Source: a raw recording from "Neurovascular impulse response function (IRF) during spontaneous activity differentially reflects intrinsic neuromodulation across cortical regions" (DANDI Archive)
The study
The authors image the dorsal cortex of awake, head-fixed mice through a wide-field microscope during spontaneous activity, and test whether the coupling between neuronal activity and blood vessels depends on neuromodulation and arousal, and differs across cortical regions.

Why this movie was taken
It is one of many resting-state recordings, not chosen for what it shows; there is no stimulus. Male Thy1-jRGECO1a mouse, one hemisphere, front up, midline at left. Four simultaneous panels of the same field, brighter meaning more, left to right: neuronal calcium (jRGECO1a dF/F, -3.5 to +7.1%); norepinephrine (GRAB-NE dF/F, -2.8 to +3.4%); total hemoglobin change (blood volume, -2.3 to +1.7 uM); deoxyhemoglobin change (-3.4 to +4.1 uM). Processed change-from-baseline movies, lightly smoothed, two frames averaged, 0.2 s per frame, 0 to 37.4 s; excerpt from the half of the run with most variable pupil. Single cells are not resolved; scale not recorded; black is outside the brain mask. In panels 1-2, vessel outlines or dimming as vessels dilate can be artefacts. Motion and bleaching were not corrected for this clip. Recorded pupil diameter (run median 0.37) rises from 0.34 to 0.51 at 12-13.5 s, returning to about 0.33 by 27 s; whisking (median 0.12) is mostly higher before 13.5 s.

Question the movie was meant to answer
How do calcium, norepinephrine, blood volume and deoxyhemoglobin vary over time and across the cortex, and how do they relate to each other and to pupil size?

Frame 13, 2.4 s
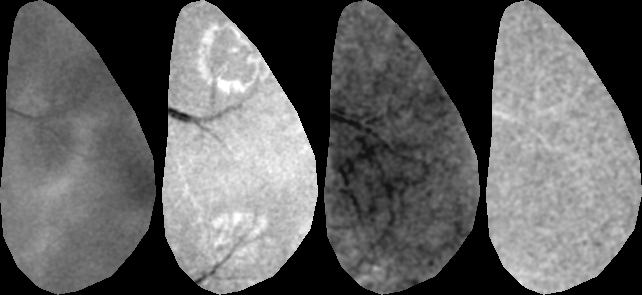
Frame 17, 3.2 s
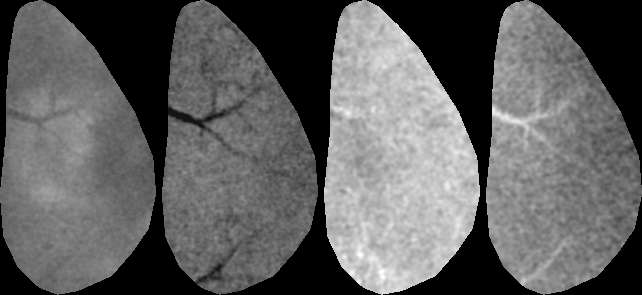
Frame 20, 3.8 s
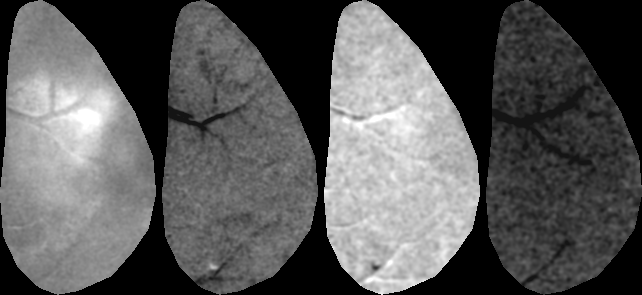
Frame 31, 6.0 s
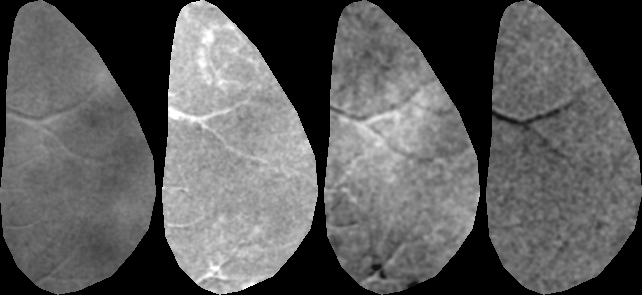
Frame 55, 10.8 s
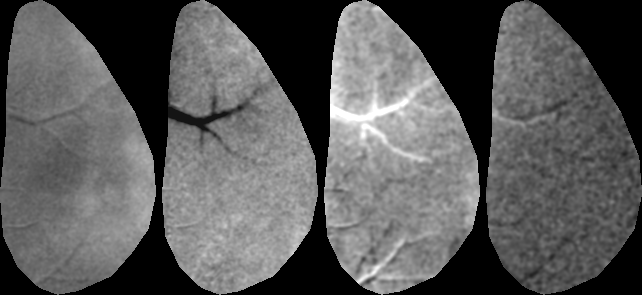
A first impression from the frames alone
High-contrast GRAB-NE zones flip from brighter to darker than surrounding cortex, offering an internal test of transmitter versus absorption. Seen: the same frontal ring is brighter than its surround at 2.4, 6.0, 12.6, 16.0 and 22.4 s and darker at 26.2, 32.0-33.0 and 36.2-37.4 s; the posterior patch also flips. I treated these as dense expression, but the contrast is informative: uniform blood absorption scales all tissue fluorescence by the same fraction and alone should not reveal the ring, whereas sensor-dependent change should. Inference: ring minus surround may be a relatively blood-insensitive norepinephrine signal. Its appearance at 2.4 and 22.4 s, when I attributed the steps to absorption, would then mean that some fast steps contain real release. Non-tissue background light diluting weakly expressing areas could also produce the contrast.

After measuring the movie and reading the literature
Sensor patches flip, but still follow blood volume
Sharp ring- and patch-shaped zones in a norepinephrine-sensor movie of mouse cortex do switch between brighter and darker than their surroundings, but mainly because they show the same signal about 1.5 times larger, and that difference closely mirrors blood volume, so it is not the blood-free norepinephrine readout that was hoped for.

What could not be tested comes first: no ligand-insensitive sensor, baseline fluorescence image or injection record was available, so what makes the zones, and what makes their signal, is inferred.

The first reader saw a frontal ring and a posterior patch in the GRAB-NE panel turn from brighter to darker than the cortex around them, and hoped that ring minus surround might be a norepinephrine signal relatively free of blood. The zones are real and confined to the sensor channel, and motion does not explain them. With noise near 0.01%, ring contrast is clearly positive in 109 of 188 frames and clearly negative in 72.

The flip has a simple form. The ring is 1.62 times its surround and the patch 1.54 times, r 0.99, whereas calcium, HbT and HbR have gains near 1 in the same pixels. The gain survives testing on the other half of the clip and removal of clipped frames. Denser sensor expression with diluted signal elsewhere is the simplest biology. Similar zones occur in 4 of 6 movies, from 2 of 4 mice.

Is the contrast blood-free? No. Hemoglobin explains more of the contrast than of the surround in 8 of 8 zones, although in only 7 of 8 at 0.1-0.6 Hz, and noise cancellation may help. In that band contrast mirrors blood volume at r -0.91 to -0.99 within 0.1 s; phase-randomised nulls and an imposed delay confirm that the measure works. Zero lag fits optical carry-over, diluted in the surround by light such as jRGECO1a crosstalk. Against this, the slopes look large for absorption, the local test agrees in only 5 of 8 zones, and sensor kinetics could hide a vascular delay. I leave the fast source open.

Nor is it only blood. In the main ring the steps at 2.4, 22.4, 24.6 and 26.2 s are mostly predicted by hemoglobin; the brightness at the pupil peak and the darkness after 32 s are not. The remainder follows pupil in 4 of 6 zones, weakening when blood history and drift are removed, and is absent in the third clip. The surround follows pupil about as well, so subtraction does not isolate norepinephrine.

So the claim that some fast steps must contain release is not supported: those are the moments blood predicts best. The reader's refuting condition, full prediction by hemoglobin, is not met either. Frame averaging, smoothing and clipping cannot draw a ring; short excerpts do limit the pupil result. A GFP-control study already found widefield GRAB-NE1m responses similar to GFP (PMC12119086). Only the within-field zone comparison was not found in print, and the source paper could not be read.

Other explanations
1. Contrast is a relatively blood-insensitive NE signal (first reader): not supported (about 5%). The weaker claim, that it contains some NE, survives.
2. Blood absorption diluted in the surround by other light, or different sensor depth. For: zero lag; local HbT coefficients, after removing shared time courses, are about 1.6-2 times larger inside than outside in 5 of 8 zones, while HbR coefficients are nearly equal in most. The lab's methods paper says low GRAB expression raises the jRGECO1a share of this channel. Against: 3 of 8 zones do not show it; the HbT slope in the main zones (-1.35 to -1.89 %/uM) looks too large for absorption left after correction (my estimate, pathlength scale unavailable); slope differs about two-fold between clips of one mouse. About 50% for the fast part.
3. Real NE release driving vasoconstriction. For: the study's hypothesis and the points against rival 2. Against: HbT does not lag contrast (8 of 8). Caveat: slow sensor kinetics could hide a vascular delay, and in a near-periodic signal lag is weak evidence. About 35%.
4. jRGECO1a crosstalk alone: calcium coefficient in contrast between -0.02 and +0.10. Under 5%.
5. Motion or focus: R2 at most 0.07, one sign all round the ring. Under 3%.
6. Anatomical or optical structure: no ring in HbT, HbR or calcium. Under 3%.
7. Blood correction error alone: HbT and HbR amplitudes are nearly equal inside and outside (within 12%), so a shared multiplicative error should cancel unless light is diluted.
8. Processing of the clip: two-frame averaging, 1-1.5 px smoothing and 8-bit clipping act alike inside and outside the zones and cannot draw a ring; clipping only shrinks extremes. Excerpting matters: each clip has one or two pupil events, chosen from the most pupil-variable half in the clips that carry pupil data.

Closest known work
Nearest: PMC12119086 (opened). GFP controls show activity-like blood occlusion signals, and widefield GRAB-NE1m responses resemble GFP responses. Same: GRAB-NE channel closely tied to blood. Differs: no within-field dense-versus-sparse comparison; in two-photon GFP cells amplitude did not depend on expression level; the sensor version may differ.
PMC11177117 (opened): same type of microscope, authors include Rauscher, Devor and Thunemann; Beer-Lambert blood correction, 3-9% jRGECO1a crosstalk and a warning about low GRAB expression. Same: explains possible dilution. Differs: GRAB-ACh, no ring zones in the passages read.
PMC12692548 (opened): review of noradrenergic slow vasomotion; general support for rival 3 only.
Left as new: only the within-field observation that high-gain zones give a contrast that still mirrors HbT without delay (8 zones, 2 mice).

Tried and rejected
- Contrast as independent information: largely a scaled copy of the surround (r 0.73-0.97).
- Gain by frequency band: main ring 1.51 slow, 1.87 middle, 1.44 fast; patch 1.54, 1.61, 1.31. It does not separate NE from blood.
- Contrast as a better pupil readout than the surround: not so. Raw pupil correlation is 0.51 vs 0.66 (ring) and 0.72 vs 0.76 (patch); in other6 it is -0.28 and -0.40.
- Motion and calcium crosstalk: small.
- Local HbT test: 5 of 8 zones, suggestive only.
- Zone growth across sessions: other6 zones look smaller, session dates not given, no claim made.
- Hollow interior: low gain in Thy1_288 (0.72 posterior, 0.92 frontal vs 1.06 mid-cortex), near normal in the main ring (0.96 vs 1.01); cause unknown.

